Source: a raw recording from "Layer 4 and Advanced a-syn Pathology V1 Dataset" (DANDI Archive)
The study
Alpha-synuclein preformed fibrils, which seed Lewy-like aggregates, were injected into mouse primary visual cortex (V1), and neuronal calcium was imaged there in vivo, in layer 4 at 3-6 months and in another mouse line at an advanced stage of pathology.

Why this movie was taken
It is one of many runs collected to follow V1 activity after injection; nobody chose it for what it shows, and it may be uneventful. Live Scnn1a-Cre:GCaMP8s mouse 1420, 3 months after injection; fibrils or control is not stated. Spontaneous run, no stimulus listed. Two-photon imaging of GCaMP8s, a calcium indicator mainly in layer 4 excitatory neurons, brighter when they fire; it does not label aggregates. Left: fluorescence, fixed contrast. Right: same field, rise above each pixel's 30th percentile in this clip (dF/F), black 0% to white +69%; fine speckle is noise, embossed edges are tissue motion. Raw rate 10 Hz; 4 raw frames averaged per frame (0.4 s), so brief events are blurred. 150 frames, 0 to 59.6 s, from raw frames 2329-2928 of 3000. Rigidly aligned (largest shift 3 px), smoothed, resized; bleaching not corrected. Scale not recorded; picture may be rotated or mirrored.

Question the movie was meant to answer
Without a listed stimulus, which cells change in calcium signal, when and how often, and is any activity shared between cells?

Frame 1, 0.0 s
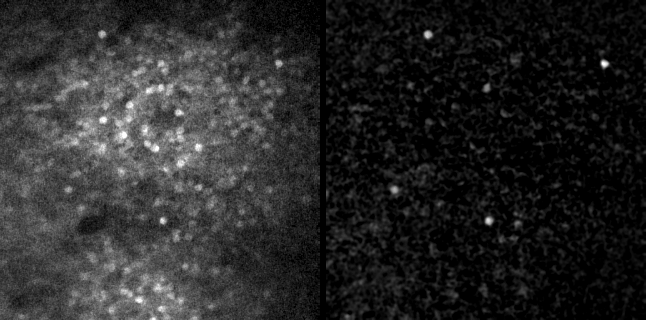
These are excitatory neurons of primary visual cortex, mostly in layer 4, where they receive visual input from the thalamus and pass it on, mainly to the upper layers, while exciting one another and being restrained by local inhibitory cells that this label does not show. When a neuron fires, calcium enters through voltage-gated channels and binds GCaMP8s, which brightens and then dims as calcium is pumped out, so each flash is a smoothed report of spikes. With no listed stimulus, the run probes ongoing activity driven by thalamic input, recurrent excitation and brain state. Seeded alpha-synuclein could disturb synapses and shift that balance, but aggregates are invisible here and this animal's treatment is not stated.

At this moment the network is sparsely active. Labelled cell bodies crowd the centre and a second patch beyond a dark oval, probably a blood vessel, yet only about four scattered cells stand clearly above their own baselines, one of them close to that vessel, with a few weaker rises elsewhere. Many bright central cells show little rise, so their brightness probably reflects indicator level, resting calcium or steady firing. The active cells are far apart, and one frame cannot tell whether they share an input or merely coincide.

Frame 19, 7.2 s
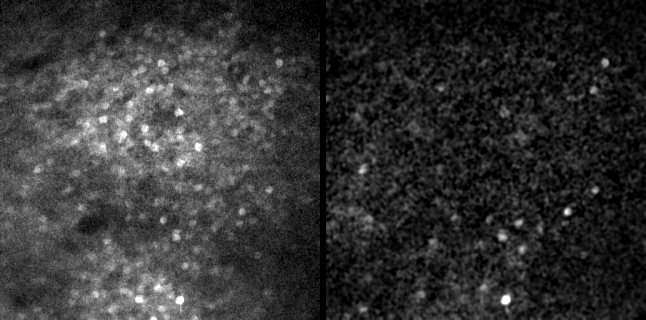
Activity passes among cells with staggered onsets, until several separated neurons switch on close together near 6.4 s. Of the cells active at the start, the one at the outer edge of the central group falls back within about 2 s, while a distant one fades, stays quiet, then rises again by 6.8 s. A cell between the two patches, well away from the vessel, switches on between 1.2 and 2.4 s and stays raised through 7.2 s. GCaMP8s usually decays much faster than this, so this cell is probably firing repeatedly. Two neighbours nearby also stay raised or fluctuate, and a third brightens gradually from about 3.6 s.

Between 6.0 and 6.8 s about five cells start or strengthen, including one in the second patch that flickered weakly around 0.8 to 1.6 s and is now very bright, so by 7.2 s a dozen or more are raised. A slight diffuse rise accompanies them while cell bodies stay equally sharp, so a mild shared increase in drive, with local axon and dendrite signal, fits better than a focal shift. The clustered onsets suggest shared input, but amplitudes differ and other cells were already active, so this is not one population burst.

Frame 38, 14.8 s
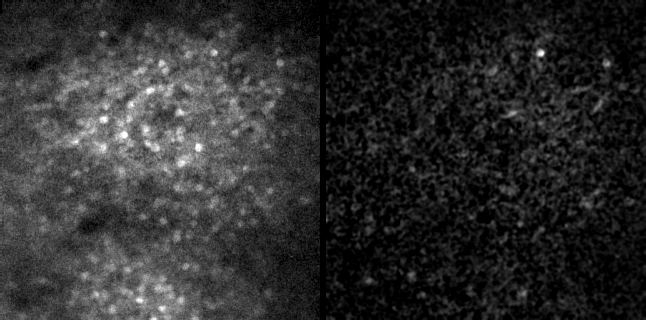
The mild rise in activity breaks up, and firing passes to a few other cells. The very bright cell in the second patch and the sustained cell between the patches are still raised at 8.4 s, then decline over about 4 s with small rebounds near 10 to 11 s, and are near baseline by 12.4 s. That is slower than calcium clearance alone should be, so their firing probably tapers off. One cell at the far edge of the central group fluctuates, with a distinct new rise around 11.6 s, and a cell near the vessel flashes only around 8.4 s.

Two adjoining cells on the vessel's other side, already mildly raised, strengthen between 11.2 and 13.2 s, one peaking near 12.0 s and the other near 13.2 s, and fade by 14.8 s. Another second-patch cell is raised at 8.4 s, dips, then peaks at 11.6 to 12.4 s, after a brief haze with a few weak rises over that patch near 10.8 s. Shared input or local coupling could explain the pair, but its unequal peaks show separate spike trains.

By 14.8 s a previously quiet cell at the central group's edge, rising since 14.0 s, is strongly active. The streaks elsewhere look like tissue motion, which could also hide weak activity.

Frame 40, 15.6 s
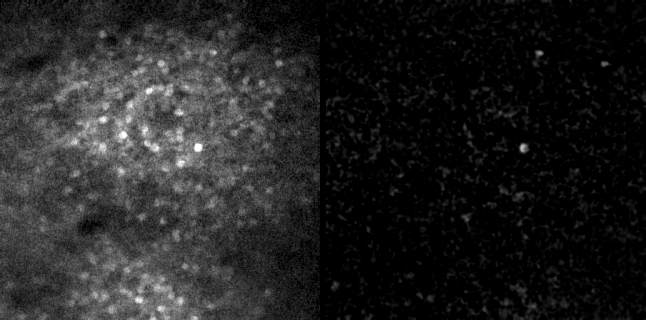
Firing passes from one cell to another within a second. The edge cell that was strongly active at 14.8 s dims markedly by 15.2 s and is weak at 15.6 s, a fast fall that fits a brief burst ending and calcium being cleared. Meanwhile, a cell in the central group rises at 15.2 s and is the strongest responder at 15.6 s, though only modestly raised. It was already among the brightest cells, so high resting fluorescence does not stop it from showing a fresh transient. The cell at the far edge halves its rise by 15.6 s. The two larger signals run in opposite directions in well-separated cells, which gives no sign of a common burst.

The diffuse signal also drops across the field at 15.6 s, by about 6% of total fluorescence within one frame. Cell bodies keep their sharpness, so movement out of focus does not explain it. Reduced activity in shared axons and dendrites is more likely, as neuropil signal in V1 is known to rise and fall together over at least 200 micrometres (PMC5519560), although an overall brightness change is not excluded.

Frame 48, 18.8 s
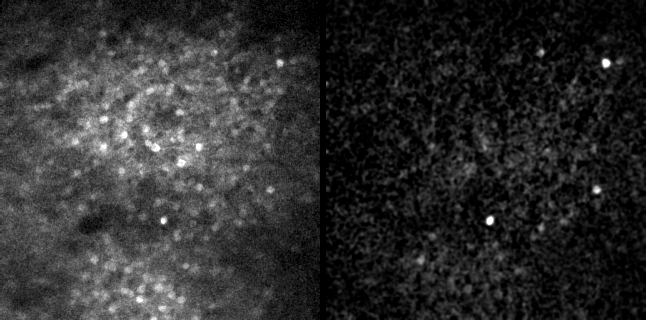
The network passes through a quiet spell, then a few widely spaced cells fire strongly, one after another. The central cell that led at 15.6 s is nearly back to baseline by 16.0 s, when almost no cell stands out except the still weakly raised edge cell. A cell at the far edge, only weakly raised until 16.8 s, jumps by 17.2 s and stays high through 18.8 s, longer than a single brief GCaMP8s transient should last, so it is probably firing repeatedly. A cell between the patches is faintly raised at 17.2 to 17.6 s, then surges from 18.0 to 18.4 s, and a third, on the outer side, appears at 18.4 s and strengthens by 18.8 s.

Around 16.8 to 17.6 s a few cells bordering the second patch rise weakly together and then fade. A clearer rise on the central group's far flank and a returning haze there share this moment, so a brief wider increase in drive fits better than input to the second patch alone.

The diffuse signal bottoms near 16.0 to 16.4 s and recovers by 17.2 s. Cells stay sharp at that low point, so reduced shared axon and dendrite activity is more plausible than a focal shift.

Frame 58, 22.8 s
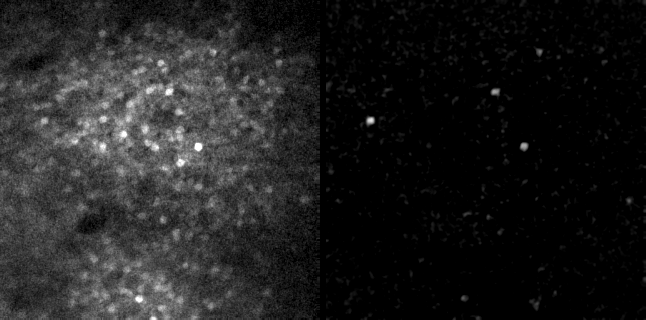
The network stays sparsely active as firing moves from the outlying cells into the central group. The cell between the patches holds high until about 19.2 s and fades to near baseline by 21.6 s, slower than a single GCaMP8s decay should be, so its firing probably tapers off instead of stopping abruptly. The outer-side cell fades sooner, while the far-edge cell dims by 20.8 s, flashes again at 21.6 s and then falls, suggesting separate bursts.

A bright central cell begins rising at 20.0 s and stays strong from 20.4 to 22.0 s, with a weak, brief rise in its neighbour. A second central cell follows, becoming strong by 21.2 s, so the two overlap but start almost a second apart; shared input is possible, not shown. On the opposite flank, a new cell switches on at 22.4 s and is already dimming at 22.8 s.

The diffuse signal drops again by 22.8 s while cell bodies stay sharp, favouring reduced axon and dendrite activity over defocus, though an overall brightness change could contribute, including to the two central cells' dimming.

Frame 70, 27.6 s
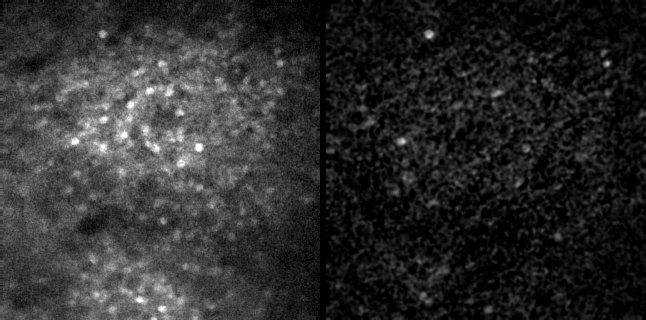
The network passes through its quietest spell so far, then activity returns cell by cell. By 24.4 s the flank cell that was strong at 22.8 s has nearly reached baseline, as after a brief burst, while the two central cells hold only faint rises. Those two then diverge: one rises again from 25.2 s and peaks around 26.8 s, probably through renewed repeated firing, as the other keeps fading until a weak rise at 27.6 s. Their earlier overlap therefore looks less like a fixed pairing. The flank cell flashes modestly at 26.8 s, and by 27.6 s three widely separated cells around the central group's margins are active, with the two strongest absent at 26.8 s.

The diffuse signal bottoms near 24.4 s and climbs for about 3 s, before those margin cells appear. This slow climb could reflect recovering shared drive in axons and dendrites, perhaps following brain state, but slight changes in cell outlines by 27.6 s leave a small focal shift possible.

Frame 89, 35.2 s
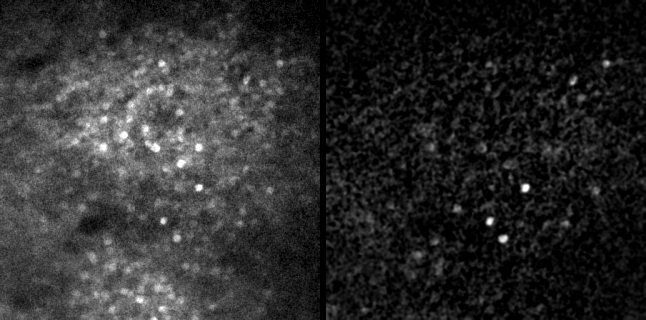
Activity runs down to another lull, restarts almost at once in a few central and far-edge neurons, then recruits a local group between the two patches, the clearest sign so far of shared activity among nearby cells. The outer cell active at 27.6 s stays strong through 30.4 s, probably firing repeatedly, then fades, while cells beside the second patch rise and fade around 30 s. By 31.2 s few other cells stand out.

At 31.6 s three separated cells, a bright one at the central group's outer edge and two toward its far edge, jump within a single 0.4 s frame, which suggests common input. They outlast one brief transient, so they probably fire several times. By 32.8 s another central cell flashes briefly, and the cell between the patches is strong. Its two neighbours are weakly raised by then. One climbs in steps to 34.0 s; the other jumps at 33.6 s and is the strongest at 34.0 s. All three remain bright at 35.2 s. Their staggered onsets but overlapping, sustained signals suggest common input or recurrent excitation, probably with repeated firing.

Weaker rises in cells near the vessel and a diffuse increase peak around 34.0 s. Cell bodies stay sharp, favouring a mild rise in local drive over defocus.

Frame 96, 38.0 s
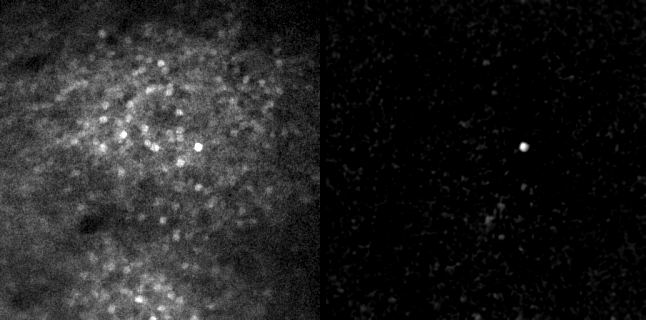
The local group between the two patches winds down, and the network drops into another deep lull with one cell still firing. The group's three cells do not stop together: the neighbour that joined in steps is already much weaker at 35.6 s and leads the fall, while the last to jump and the sustained cell hold into 36.0 s and are weak by 36.8 s. Like their staggered onsets, this suggests overlapping input with separate spike trains rather than one common burst.

At 36.0 s a bright cell at the central group's near edge, not raised at 35.6 s, switches on and stays strong through 38.0 s with a dip at 37.2 s, probably firing repeatedly. A few weaker cells on the central group's opposite side rise around 35.6 to 36.8 s, then fade.

The diffuse signal rises at 35.6 to 36.0 s, then falls to almost nothing by 38.0 s. Cell bodies are sharp at that low point, favouring reduced axon and dendrite activity over defocus, though an overall brightness change could contribute. The surviving cell's firing is evidently not tied to that shared decline.

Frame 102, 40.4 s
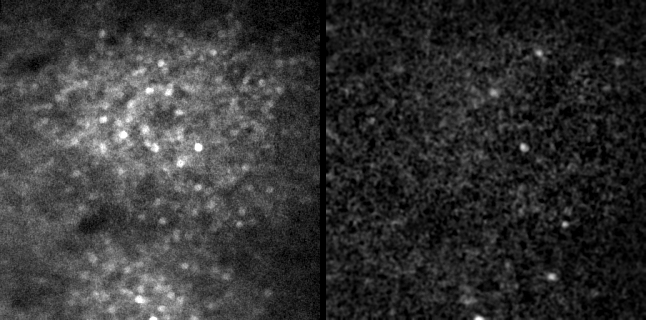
The network leaves its lull through a loose, field-wide recruitment: instead of one cell handing over to the next, about eight scattered cells start rising within roughly a second. Until 38.8 s the near-edge central cell is almost alone, still strong after nearly 3 s, so it is probably still firing repeatedly. From 39.2 s faint rises appear elsewhere, and by 39.6 to 40.0 s cells at the central group's outer margin, between the patches, and in and beside the second patch are raised, including one at the field border. Their clustered onsets across both patches fit a shared increase in drive better than local coupling, though amplitudes and timing still differ.

By 40.4 s most of these cells are dimming, as after brief bursts, while the border cell stays bright. The long-active cell holds steady to 40.0 s and is slightly weaker at 40.4 s, so its firing may be starting to taper. The diffuse signal keeps climbing, most over the central group. Cell bodies lose little of their contrast at 40.4 s, so rising axon and dendrite activity is a likelier cause than a focal shift.

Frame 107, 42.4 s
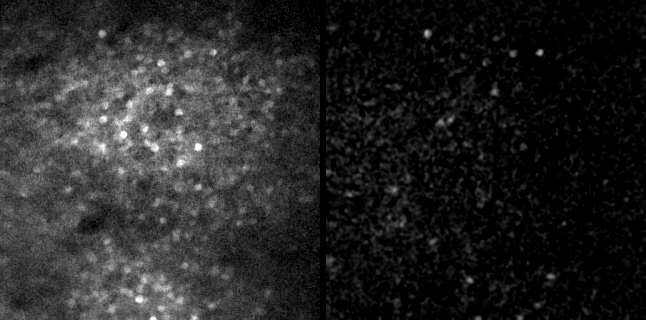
The first recruitment fades, a second, briefer one follows at about 41.2 s, and firing then settles on a few cells along the central group's outer margin. The border cell dims gradually from 40.4 s and is weak by 42.0 s. At 41.2 s a cell between the vessel and the second patch switches on sharply, the cell beside the second patch, partly faded at 40.4 s, brightens again, and others in and around that patch and on the central group's flank rise. Most fade within about a second, as after brief bursts. Rises in both patches suggest another pulse of shared drive. The near-edge central cell holds level to 41.2 s and then drops, so its long firing has probably ended.

One margin cell, already raised at 40.4 s, stays raised to 42.4 s, joined by 42.0 s by a neighbour and a distant cell, perhaps through partly shared input.

The diffuse signal is high around 40.8 to 41.6 s, then collapses. Cell outlines soften slightly at 40.8 to 41.2 s, clearly at 41.6 s, and sharpen again as it falls, so focal movement probably adds to any change in axon and dendrite activity. The margin cells' persistence shows their firing is not simply this shared signal.

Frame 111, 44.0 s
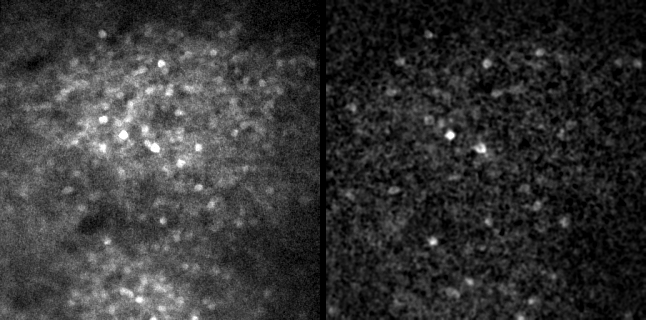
Firing moves from the outer margin back into the central group, where two nearby cells are recruited one after the other. The three margin cells weaken unevenly after 42.4 s, as after bursts that taper off. One of the brightest central cells is faintly raised at 42.8 s, strong by 43.2 s, peaks around 43.6 s and is still high at 44.0 s, so it probably fires several times. Its neighbour shows a clear rise only at 43.6 s and strengthens by 44.0 s; its ring-like signal fits calcium reported by cytoplasmic GCaMP8s around a dimmer nucleus. The lag with overlap allows shared input or recurrent excitation, but does not show either.

Beside the vessel, a cell climbs gradually from a faint signal to a strong one by 44.0 s, while a cell on the central group's flank brightens only around 42.8 to 43.2 s. At 44.0 s the diffuse signal jumps across the field and several more cells rise weakly. Cell bodies keep nearly all their contrast, so a shared increase in axon and dendrite activity and drive is more likely than a focal shift, though such weak rises on a brighter background remain uncertain.

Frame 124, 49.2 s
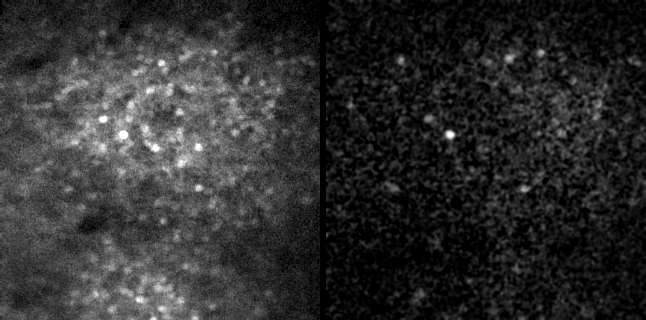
One central neuron fires persistently while, around it, the network passes through its broadest recruitment so far, near 46.4 to 47.2 s. The central cell already active at 44.0 s is weaker at 44.8 s, then much stronger by 45.2 s. It stays bright to 48.8 s and is only slightly dimmer at 49.2 s, which probably means renewed repeated firing. Its ring-like neighbour rebounds only slightly and then declines, so their overlap was not a lasting coupling.

At 46.4 s about half a dozen cells across the central group and its flanks jump together, and by 47.2 s nearly twenty are raised, roughly three times the usual number. Along the outer margin, one cell is bright from about 45 to 48 s, a second peaks at 45.6 s and again at 47.2 s, and a third surges at 47.2 s. The vessel-side cell fades by 45.6 s and flashes again at 46.8 to 47.6 s. Cell bodies stay sharp, so a pulse of shared drive is likely, although onsets spread over about a second and many rises are brief.

A cell between the patches, up since 46.4 s, strengthens at 47.6 to 48.4 s. Two more central cells flash together at 48.0 to 48.4 s as the diffuse signal peaks, then dim by 49.2 s, perhaps from another brief shared input.

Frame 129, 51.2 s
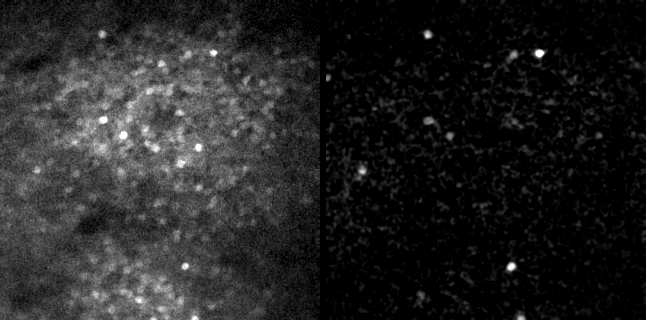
The persistent central neuron finally winds down, and after a brief lull, firing restarts at the second patch and then appears in distant cells. The central cell weakens at 49.6 s and is down to a weak rise by 50.0 s, when little else stands out, so its long run of repeated firing has probably ended.

At 50.4 s two cells, one beside the second patch and one at the field border, switch on strongly within the same 0.4 s frame, with a mild haze over that patch. Their matched onset suggests shared local input, but the border cell dims by 51.2 s while the other stays bright, so their spike trains probably differ. A cell at the central group's outer margin follows at 50.8 s and remains strong. By 51.2 s two more isolated cells are clearly active, one beyond that margin and one on the flank.

The tissue also moves here: cell outlines soften from 49.6 s and are most blurred at 50.8 s, probably a shift in depth, perhaps because the animal moved. Weak cells could be hidden then, and the central cell's near-disappearance at 50.8 s is partly this. The new cells stay bright once outlines sharpen at 51.2 s, when the diffuse signal is almost gone, so their firing is real. The sequence could reflect spreading drive, or independent bursts.

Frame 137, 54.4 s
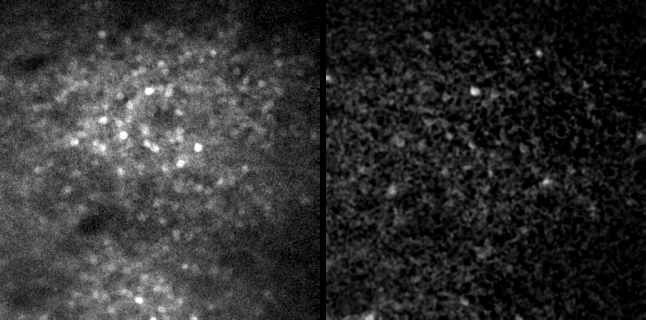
Scattered firing persists for about 2 s, then winds down cell by cell as a single central neuron takes over as the strongest responder. The border cell, partly dimmed at 51.2 s, is brightest again at 51.6 s and stays raised until about 53.6 s, while its earlier partner beside the second patch is weak by 52.4 s. Their matched onset at 50.4 s therefore did not lead to matched firing. The flank cell weakens from 52.4 s. The margin cell stays strong until 52.4 s and the isolated cell beyond it until about 53.2 s, longer than one brief transient should last, so both probably fired repeatedly. Meanwhile a cell at the far side peaks near 52.8 s and the near-edge central cell is modestly raised from 52.8 to 53.6 s, so about ten cells remain active to 54.0 s.

A bright central cell starts rising at 53.2 s, is strong by 54.0 s and stays raised at 54.4 s, when most earlier cells are faint or gone. Two other central cells hold only modest rises through most of the interval.

The diffuse signal is very low at 52.4 s, then climbs from 53.2 s across both patches. Recovering axon and dendrite activity could contribute, but cell outlines soften slightly by 54.4 s, so a small focal shift is also possible.

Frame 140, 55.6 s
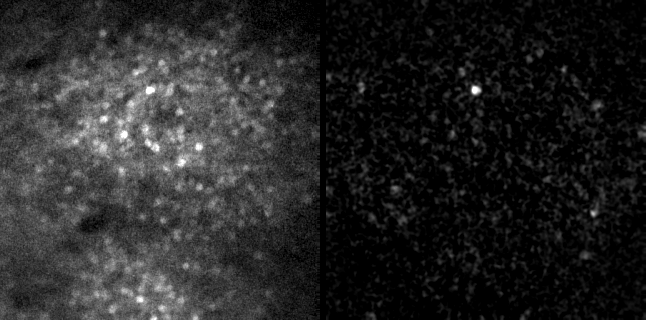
One central neuron keeps building its response while shared activity around it ebbs. The cell that took over at 54.0 s strengthens by 54.8 s, peaks around 55.2 s and is still strong at 55.6 s. That rise over about 2 s since its faint start suggests a train of spikes, with calcium accumulating faster than it is cleared. A nearby central cell brightens only modestly at 55.2 s and is dimming by 55.6 s, so any input they share drives them very unequally.

On the central group's outskirts away from the vessel, an outlying cell switches on clearly at 55.2 s and remains raised, while two other outer cells weaken from their 54.4 s levels, one after a small rebound. A vessel-side cell holds a modest rise that fades by 55.6 s.

The diffuse signal falls, partly returns at 55.2 s and drops again. Axon and dendrite activity or slight focal movement could contribute, but the central cell's strengthening does not follow it.

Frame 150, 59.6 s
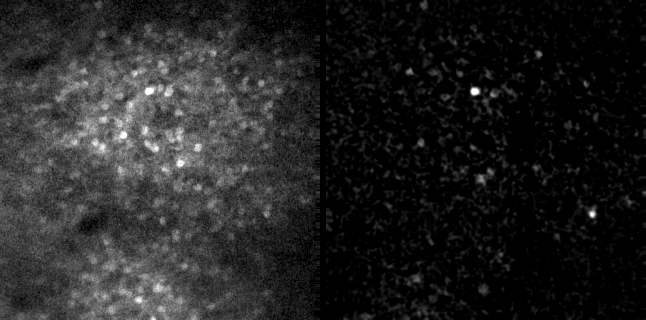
One central neuron keeps firing while the surrounding network stays mostly quiet. The cell that took over at 54.0 s dips slightly around 56.8 s, strengthens by 57.6 s and is still bright at 59.6 s. Slow calcium clearance alone would not restore its brightness, so spikes probably keep arriving, although the display ceiling may hide finer bursts. The outlying cell that switched on at 55.2 s also persists, dimming around 57.6 s and recovering by 59.6 s, probably through renewed firing.

Two adjoining cells at the central group's near edge appear faintly at 57.6 s, with one leading at 58.4 s, and remain modestly raised. Shared input is possible, but so is overlapping signal. The diffuse signal falls at 56.8 s and partly returns while the central cell stays strong, so its activity is not simply that shared signal.

Over this minute, sparse, staggered firing predominates, with occasional loose recruitment but no clear population-wide burst. Without treatment information, none of this can be attributed to alpha-synuclein.

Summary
Excitatory neurons, mainly in layer 4 of V1, carry visual input and excite one another; spikes admit calcium, which brightens GCaMP8s. With no listed stimulus, the network stayed sparse and changeable, usually with about six cells raised at once and none in the deepest lull near 24 s. Against this, looser recruitments stood out: about a dozen cells by 7.2 s, a local trio between the patches at 34.0 to 35.2 s, about eight cells at 39.6 to 40.0 s, a second wave at 41.2 s, and the broadest, nearly twenty cells, by 47.2 s. Otherwise, firing mostly passed between a few separated cells. Some signals faded within about a second, as after brief bursts; others lasted seconds, notably two central neurons at 45.2 to 49.2 s and 54.0 to 59.6 s, probably firing repeatedly. A diffuse signal waxed and waned by up to about 17%, mostly with cells still sharp, so axons and dendrites are its likeliest source, though overall brightness is not excluded; clear blur was confined to moments such as 41.6 and 50.8 s. Disease effects cannot be judged.

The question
Largely answered for this minute. Scattered neurons change in the central group, at its margins, between the patches and in the second patch: about 130 sites rose at least once, half of them only once. Half the rises lasted 0.8 s or less; some exceeded 5 s. Sharing is real but loose: the peak of about 18 sites away from the field border exceeds the 12 to 15 expected if each cell's activity were shifted independently in time, and the number of active cells follows the diffuse signal (correlation 0.63). Near neighbours were no more correlated than distant cells, so the trio is an exception. The lone cell at 38.0 s shows independence. Exact spike timing remains unsettled, because averaging blurs onsets, bright cells reach the display ceiling and the percentile baseline can hide steady firing.

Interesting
1. Single central neurons stay raised for seconds (36.0 to 41.2 s, 45.2 to 49.2 s, 54.0 to 59.6 s), sometimes while most others are quiet. This could mean sustained input or heightened excitability. Prolonged signals are clear; repeated firing is probable. Targeted electrical recording during imaging, with treatment known, would test this.

2. A minority recurs: ten sites supply 38% of all active time, including the far-edge cell and the cell between the patches (both raised at 0.0 and 18.8 s) and an outer-margin cell (strong at 14.8, near 46 and at 51.6 s). I am confident for this minute, not beyond it. Traces from the whole run and repeat sessions could test stability, and stimulus trials shared tuning.

3. The diffuse signal nearly vanishes at 38.0 s while one cell fires strongly, though across the minute more cells are active when it is high. Neuropil in V1 is known to be coherent over at least 200 micrometres (PMC5519560), so it may report shared drive. A calcium-insensitive reference with pupil and running records would test this. In fibril-injected mice, upper-layer neurons in another cortical area showed more spontaneous activity and synchrony (PMC8643497), so event rates and co-activation are the measures to compare once treatment is known.

